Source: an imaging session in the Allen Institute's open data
# The first hour with new pictures: VIP cells surge for a minute, then slowly begin to fill the gaps

VIP interneurons in mouse visual cortex are known to work in two ways. New pictures excite them. Familiar pictures tend to suppress them, and the cells instead become active in the pauses, ramping up further when an expected picture fails to appear (Garrett et al., 2020, eLife). That contrast comes from comparing whole sessions on different days, which leaves open how quickly one mode gives way to the other.

In the mouse described here, part of the transition took place within the first hour, and on two separate clocks. The cells' surge of activity to new pictures was mostly spent by the second encounter with each, a matter of minutes. The ramp arrived much later. Only 2 of 25 cells ramped during missing pictures in the first 20 minutes, and 13 did so in the last 20. The third part of the transition did not happen: at the end of the hour the pictures still excited the population.

## The circuit and the experiment

VIP cells, named for the vasoactive intestinal peptide they make, are inhibitory neurons whose main targets include other inhibitory neurons, the somatostatin cells. Somatostatin cells restrain the excitatory pyramidal cells and also inhibit VIP cells in return. When VIP cells win this contest, pyramidal cells can be released from inhibition. The contest is sensitive to both vision and behaviour: running favours VIP cells, while strong, high-contrast stimuli favour somatostatin cells (Millman et al., 2020, eLife).

This Allen Institute session followed 25 VIP cells in layer 2/3 of primary visual cortex, 175 µm deep, in a 135-day-old female mouse. Two-photon imaging tracked their calcium with the indicator GCaMP6f at 31 frames per second. A natural picture flashed for 250 ms every 750 ms, with grey in between, and the mouse earned water by licking when the picture changed. Occasionally a flash was omitted, 176 times in all. The mouse knew the task and had met omissions before, but had never seen these eight pictures. Five minutes of grey screen came before and after the hour of task, and ten showings of a 30-second film ended the session.

The mouse ran for 86% of the task, usually stopping only to lick. It caught 110 of 191 changes and licked on 2 of 27 sham changes. One oddity matters throughout: it does not seem to have drunk its rewards until minute 18.

Below, "activity" is fluorescence above a cell's resting level, in percent (ΔF/F), and a "response" is the extra rise caused by one flash. Values are means over the 25 cells unless stated. A little screen light reached the detector. It confirmed the timing of the pictures to within 15 ms, and all fluorescence values are net of this light and of the glow from surrounding tissue.

## 1. The surge to a new picture is mostly spent after one encounter

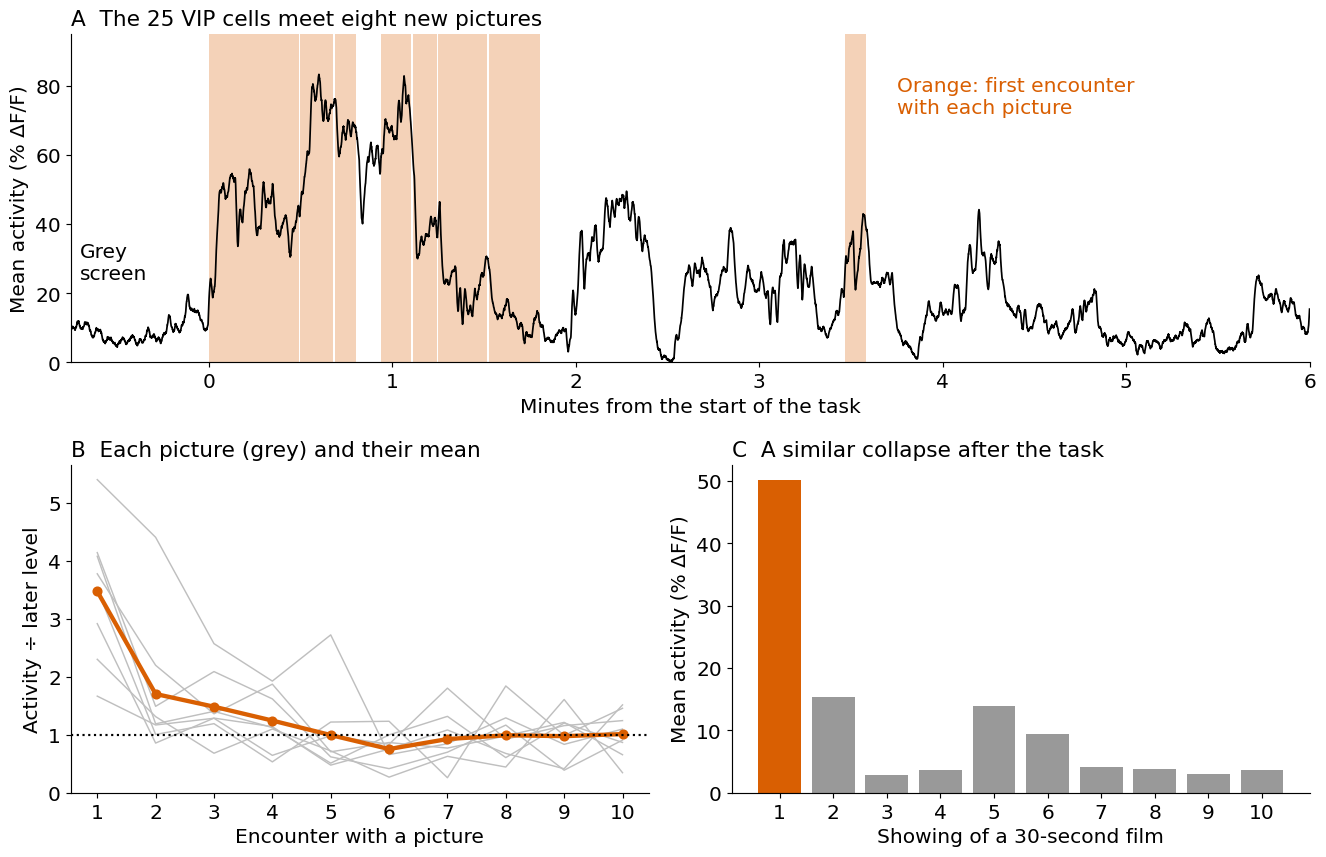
The cells averaged 54% activity during the first 75 seconds of the task, against 15% from minute five onward. No 75-second stretch in the rest of the task exceeded 26%. Nineteen cells were more active at the opening than they later were for the same pictures, three of them by a factor of seven to ten. The surge was unevenly shared: five cells supplied about four-fifths of it, while the median cell's activity roughly doubled.

Call one unbroken run of flashes of the same picture an encounter. Early in the first encounter, activity averaged 3.5 times that picture's eventual level. Over the next four encounters the mean ratio was 1.7, 1.5, 1.2 and 1.0 (panel B). Much of that tail came from one picture, which returned within the first minute and faded slowly. For the median picture, the ratio fell from 3.6 to 1.2 in a single step. For six of the eight pictures, the first encounter was the strongest of the whole hour.

General excitement at the start of the task seems an incomplete explanation. One picture happened not to appear until 3.5 minutes in, when the opening surge had largely gone, and it still drove the cells to 4.1 times its later level. The other seven arrived within two minutes, alongside five automatic rewards, so experience with a picture cannot be cleanly separated from elapsed time. Running speed was ordinary during the surge. The pupil was wide, but later moments with an equally wide pupil brought only 19% activity.

The film produced a similar collapse an hour later (panel C). Activity was 50% during its first showing, 15% during the second and 3% during the third, with a partial rebound in the fifth and sixth. Twenty-four cells were most active during the first showing. Pupil size was the same in the first two showings, and the drop held at matched running speeds. This film routinely closes these sessions, so the mouse had probably seen it on earlier days. The surge may therefore mean "not seen lately" as much as "never seen", or partly mark the end of five minutes of grey, which preceded both film and task.

A plausible mechanism is rapid weakening of the particular excitatory inputs that each picture uses. Fatigue of the VIP cells themselves fits less well, because fresh material could rouse them again.

## 2. A ramp during omitted flashes grows over the hour

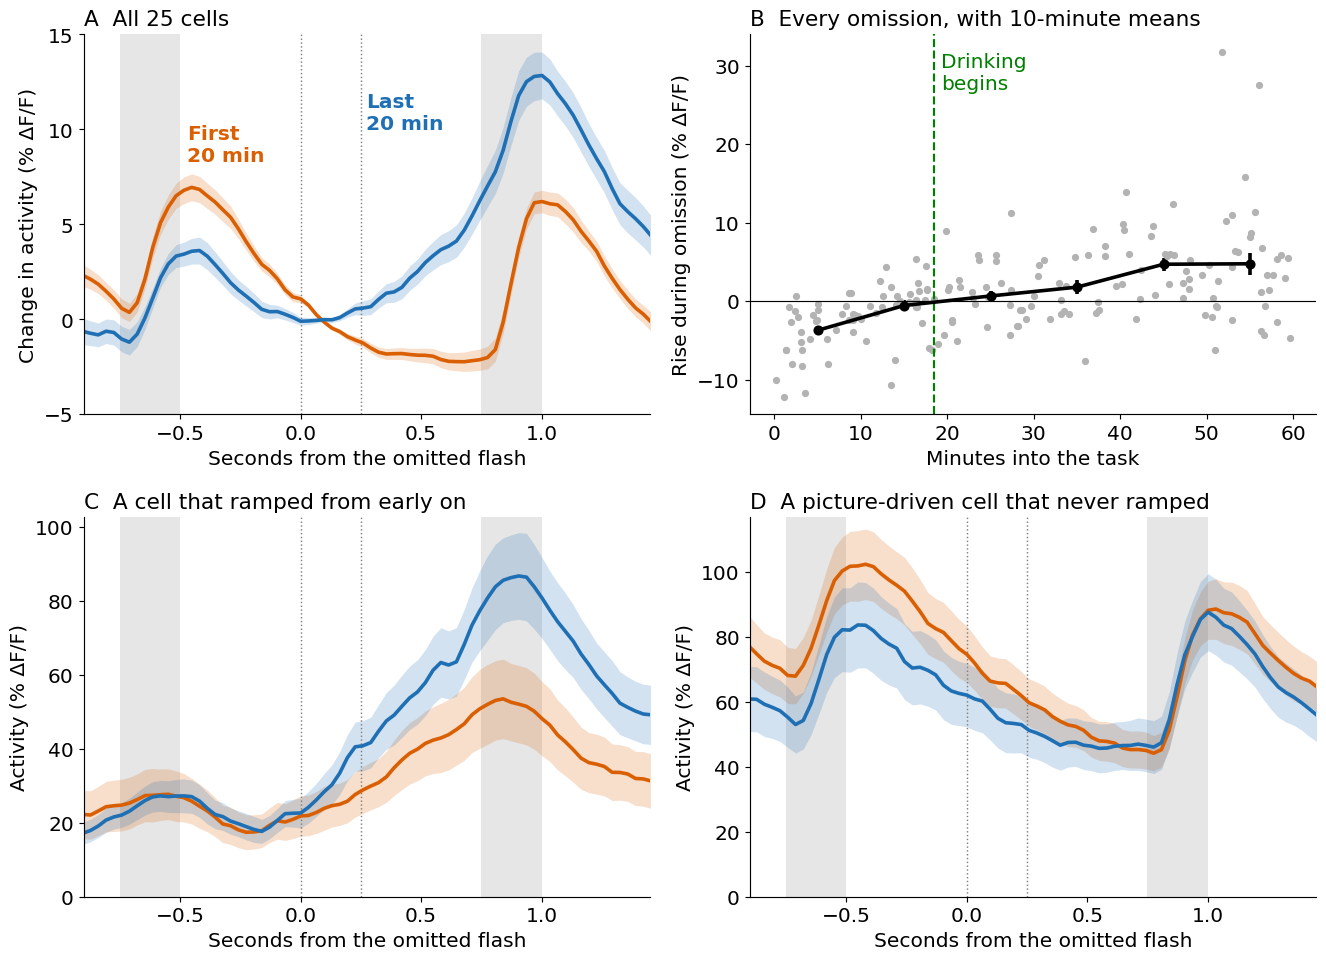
In the figure, grey bars mark flashes and dotted lines mark the missing one. Early in the session, an omission simply let the previous response fade. In the first 20 minutes, activity fell by 2.1 percentage points between the time the flash was due and the arrival of the next one. In the last 20 minutes it rose by 4.7 points (panel A). Twenty-three cells shifted in this direction, and the number with a significant ramp went from 2 to 13. The population mean crossed zero at around 20 minutes and levelled off after about 40 (panel B; rank correlation with time, 0.54).

The early fall partly reflects calcium draining away after the opening surge, but the later rise is added activity. With the first five minutes set aside, inferred firing during omissions still grew 2.7-fold. Running does not explain the growth either. For omissions after minute five when the mouse ran at about 30 cm/s without licking, the change was −1.0 points early and +6.8 late. The trend survived allowance for pupil size, picture identity and brain motion. A drifting focus is an unlikely cause, since the shift appeared in 10 of the 11 cells that dimmed and 13 of the 14 that brightened.

The ramp did depend on the mouse's state. After minute 20, it averaged +4.5 points during running and −0.8 on the 18 occasions when the mouse was nearly still. The mouse was licking on all 18, and 13 closely followed a reward, so stillness itself may not be the cause. With familiar pictures, VIP cells ramp even in stationary mice (Garrett et al., 2020, eLife).

The ramp did not displace the visual response. Responses to repeated flashes during running were 4.2% in minutes 5 to 20 and 3.9% in the last 20 minutes. Eight of the 13 ramping cells were still significantly excited by flashes late in the session. Ramping and picture-driven activity can evidently coexist in one cell and change on different schedules.

Growing familiarity is the natural reading, but there is a serious rival. The mouse began drinking at minute 18 and became much more eager afterwards. The shift was already under way by then and showed no evident step at that moment, which favours accumulating experience. Growth after minute 20 was weaker, however (rank correlation 0.25), and uncertain among omissions with running and no licking. A slow change in motivation could produce the same curve.

## 3. The ramping cells tend to be active on a blank screen

A ramp during an omission could signal a violated prediction. It could also be a cell returning to what it does whenever the screen is blank. Several observations favour the simpler account.

Cells with larger late ramps were also more active while the mouse ran in front of the grey screen after the task (rank correlation 0.64, with each cell scaled to its own variability). The link to the grey screen before the task was weaker, about 0.4. Grey-screen activity was itself higher after the task than before, 20% against 14% at the same running speed. And some cells began climbing during ordinary pauses, before anything had gone missing. One cell did this in minutes 5 to 20, and five did so in the last 20 minutes. Electrical recordings in the same task likewise show visual cortical firing ramping straight through an omission, with no distinct response at the missing onset (Nitzan and Buzsáki, 2025, Science Advances).

Two cells mark the extremes. One already ramped by 23 points in the first 20 minutes and reached 40 in the last (panel C above). It began to rise about 230 ms before ordinary flashes, and most pictures cut its climb short. It behaved much like a cell viewing familiar pictures while its neighbours were still responding to novelty.

The other was the most strongly visual cell in the field (panel D). Its best picture evoked a 55% response. It averaged 58% activity in the task even after the surge, but under 3% on the grey screen, although the mouse was often running, and it never ramped. VIP cells in one small patch thus range from those that need a picture to those that are most active without one.

A reasonable guess is that ramping cells receive a steady drive related to running or arousal, which each flash interrupts by recruiting somatostatin cells. Somatostatin cells in visual cortex are known to become more active for stimuli made familiar over days (Hayden et al., 2021, Journal of Neuroscience). A stronger steady drive, paired with stronger interruption, would yield a growing ramp without any explicit prediction.

## 4. The cells tell pictures apart, and one picture barely reaches them

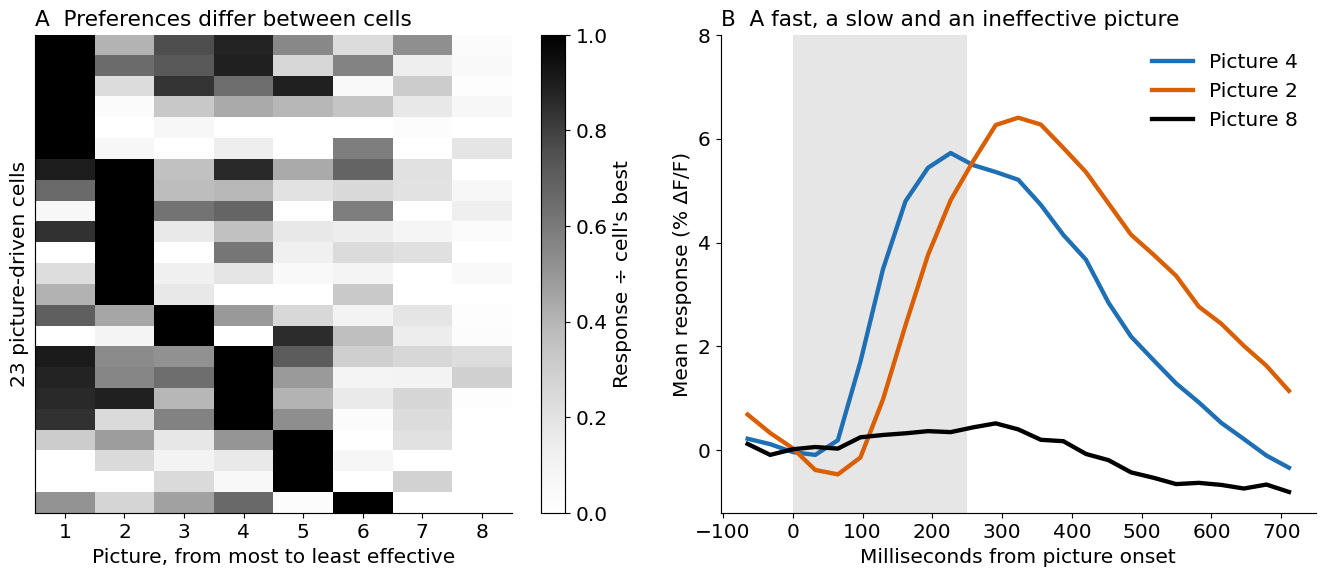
After the surge had passed, 23 cells were excited by at least one picture, and 22 responded differently to different pictures. The typical responsive cell answered five of the eight. Six different pictures served as favourites (panel A). Some cells were specialists: one gave a 28% response to its best picture and less than 8% to any other.

The pattern across the 25 cells identified the picture on 68% of single flashes from held-out encounters, where chance is 12.5%. Activity lingering from earlier flashes helped; the rise caused by one flash alone gave 53%. The picture could be read just after it had left the screen, so stray light is not the explanation. Running, pupil size and eye position together performed near chance.

The cells also shared a weak spot. Seven pictures each excited 11 to 16 cells, but the eighth excited only four. Its mean response was about 0.5%, against 6.4% for the most effective picture. Yet the mouse caught 65% of changes to this picture, compared with 58% overall. A strong response from this patch of VIP cells was not needed for detection.

Timing depended on both the cell and the picture. Among 16 strongly responding cells, the response to the favourite picture reached half its peak at a median of 145 ms, with a range of 82 to 244 ms. The fastest was the cell that began climbing before each flash. The order was nearly identical in separate halves of the data (rank correlation 0.96). Part of that order belongs to the pictures. All ten cells that responded well to both pictures 2 and 4 were slower for picture 2, by a median of 52 ms, despite similar response sizes (panel B).

These properties would follow if each VIP cell pooled a different sample of nearby pyramidal cells, all viewing roughly the same part of the scene. The weak picture may offer little to that region, or may recruit inhibition especially well.

## 5. A change doubles the response, and stopping halves it

The first flash of a changed picture evoked 8.2%, against 4.2% for repeats of the same pictures during running. Fifteen cells showed a significant enhancement. Recovery of inputs that had rested while other pictures were shown is the simplest explanation.

The enhancement was not fixed. A change evoked 1.6 times the repeat response in minutes 5 to 18, and 2.2 times afterwards, when the mouse was drinking and changes came after longer waits. Changes that drew a timely lick and changes that drew a slightly late one evoked the same response, 8.8% and 9.0%. Ignored changes evoked 5.7%, but that difference was uncertain once picture, speed and time in the session were allowed for (p = 0.1).

On the very next flash, the response was usually small. This looks like drastic adaptation, but the mouse had typically just braked to lick, and the cells' calcium was falling steeply. Measured against that falling background, the second flash evoked 1.2% after braking. On 32 changes when the mouse kept running it evoked 3.3%, close to the 3.8% expected for those pictures. Braking for a premature lick, with no picture change, also cut the response, from 3.9% to 1.8%. It recovered one flash later as running resumed.

Measured in the same way, repeat responses were 4.2% during running and 2.1% during stillness, so the cells still answered pictures when the mouse stopped. Responses were already near full size at 10 to 20 cm/s, and faster running added little. Locomotion seems to turn the cells' gain up and down within about a second, although stillness and licking nearly always coincided in this mouse.

## 6. Drinking quiets the cells

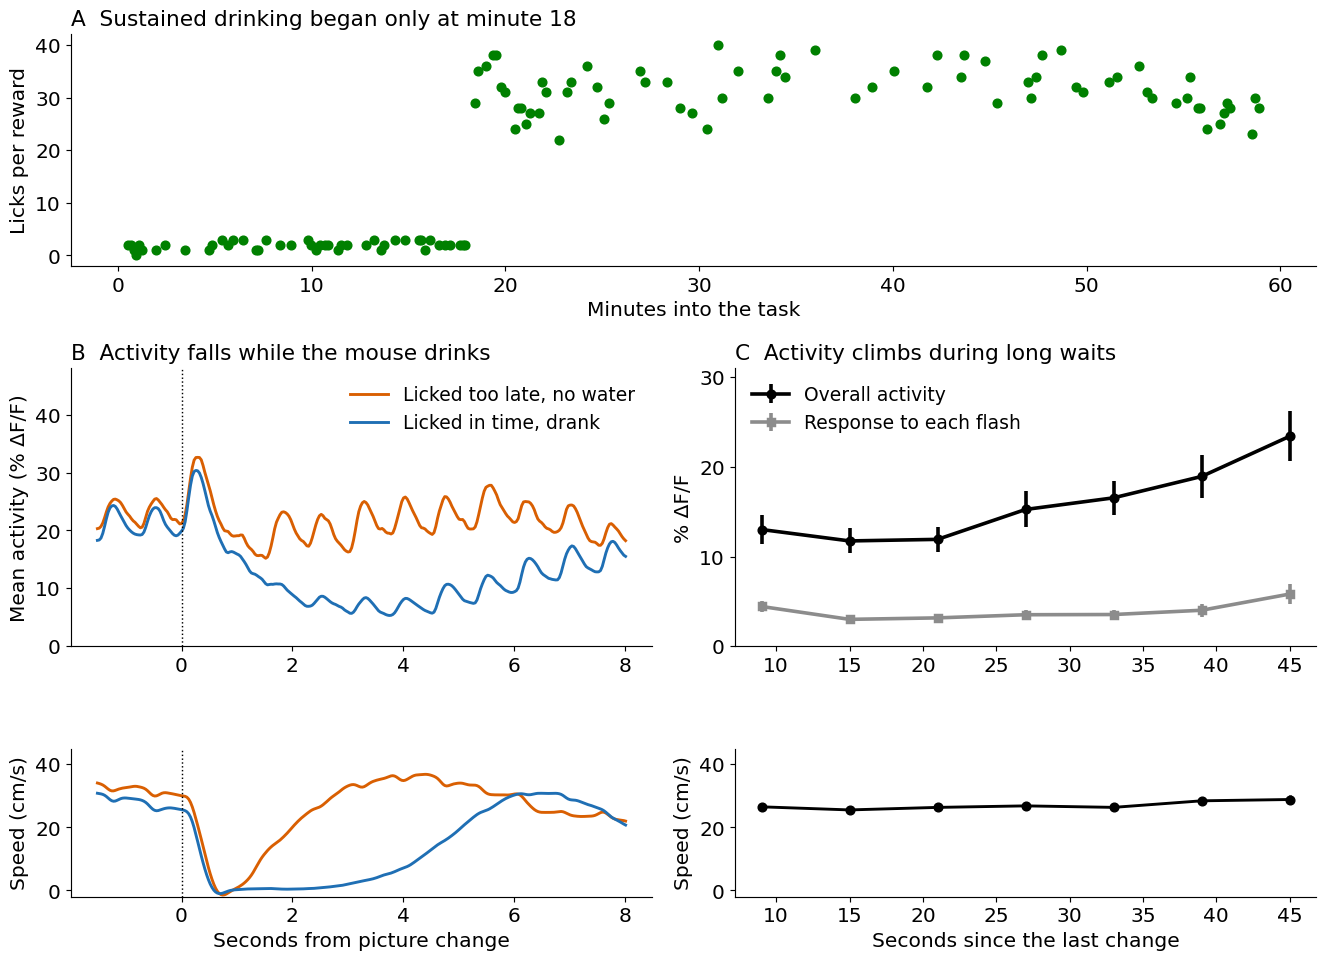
Each of the first 45 rewards drew at most three licks, and the mouse promptly ran on. From 18.4 minutes, every reward drew at least 22 licks, with a median of 31 (panel A). Premature bouts of licking rose from about two to ten per minute. The abruptness suggests that water was not reaching the mouse at first, though the recording cannot confirm this.

Once drinking had begun, the mouse supplied a useful comparison. On 69 changes it licked in time and drank. On 21 it braked in the same way but licked just too late and received nothing. The cells behaved alike in the two cases for about the first second, then diverged (panel B). Two to five seconds after the change, activity was 7% with water and 21% without. Twenty-one cells were significantly less active with water, and none was more active at any stage tested. Before minute 18, rewarded and late licks were followed by similar activity, 13% and 14%.

This contrasts with the activation of most VIP cells by reward that has been reported across the cortex during early learning of an auditory task (Szadai et al., 2022, eLife). Here the mouse was well trained, and drinking brought a long stop and a smaller pupil. Speed and pupil size accounted for about half the difference, and the remainder was uncertain (p = 0.09). Withdrawal of movement and arousal drive is the likeliest cause, and it could have hidden a small reward signal.

## 7. During long waits, activity climbs instead of adapting

Premature licks postpone the next change, so in the later part of the session the same picture often repeated for 30 seconds or more. The cells did not fade under this monotony. Their activity held level for the first 20 seconds or so and then climbed (panel C). Across 28 such waits, activity during running rose from 12% at 6 to 15 seconds after the change to 17% beyond 21 seconds. It rose in 21 of the waits, more than shifted timings would produce by chance (p = 0.003), and the rise was significant in 15 cells.

Speed and pupil size barely moved. The response to each flash also stayed about the same, 3.8% and then 4.1%. What grew was the level of activity that persisted between flashes. The cells that climbed most tended to be those with the largest omission ramps (rank correlation 0.65), which suggests a common drive. It might reflect mounting expectation of reward, or a slow weakening of the inhibition that the repeated picture recruits. Long waits alone do not explain the growth of the omission ramp, which was just as clear within the first 15 seconds after a change.

## What this session suggests

These cells appear to combine two kinds of input. One is visual: selective for pictures, enhanced by change, and greatly amplified when the pictures are first met. The other sustains activity between pictures, accompanies running, and builds over tens of seconds and over the hour. Individual cells mix the two in very different proportions.

If VIP activity releases pyramidal cells from inhibition, that release would be strongest during the first minute or two with new material, and would later spread into the pauses between pictures. This remains an inference, because neither pyramidal nor somatostatin cells were recorded, and the evidence comes from one field in one mouse with an unusual start to its session. What the recording does show is that the cells treated the same eight "novel" pictures quite differently in the first minute, the tenth and the fiftieth.

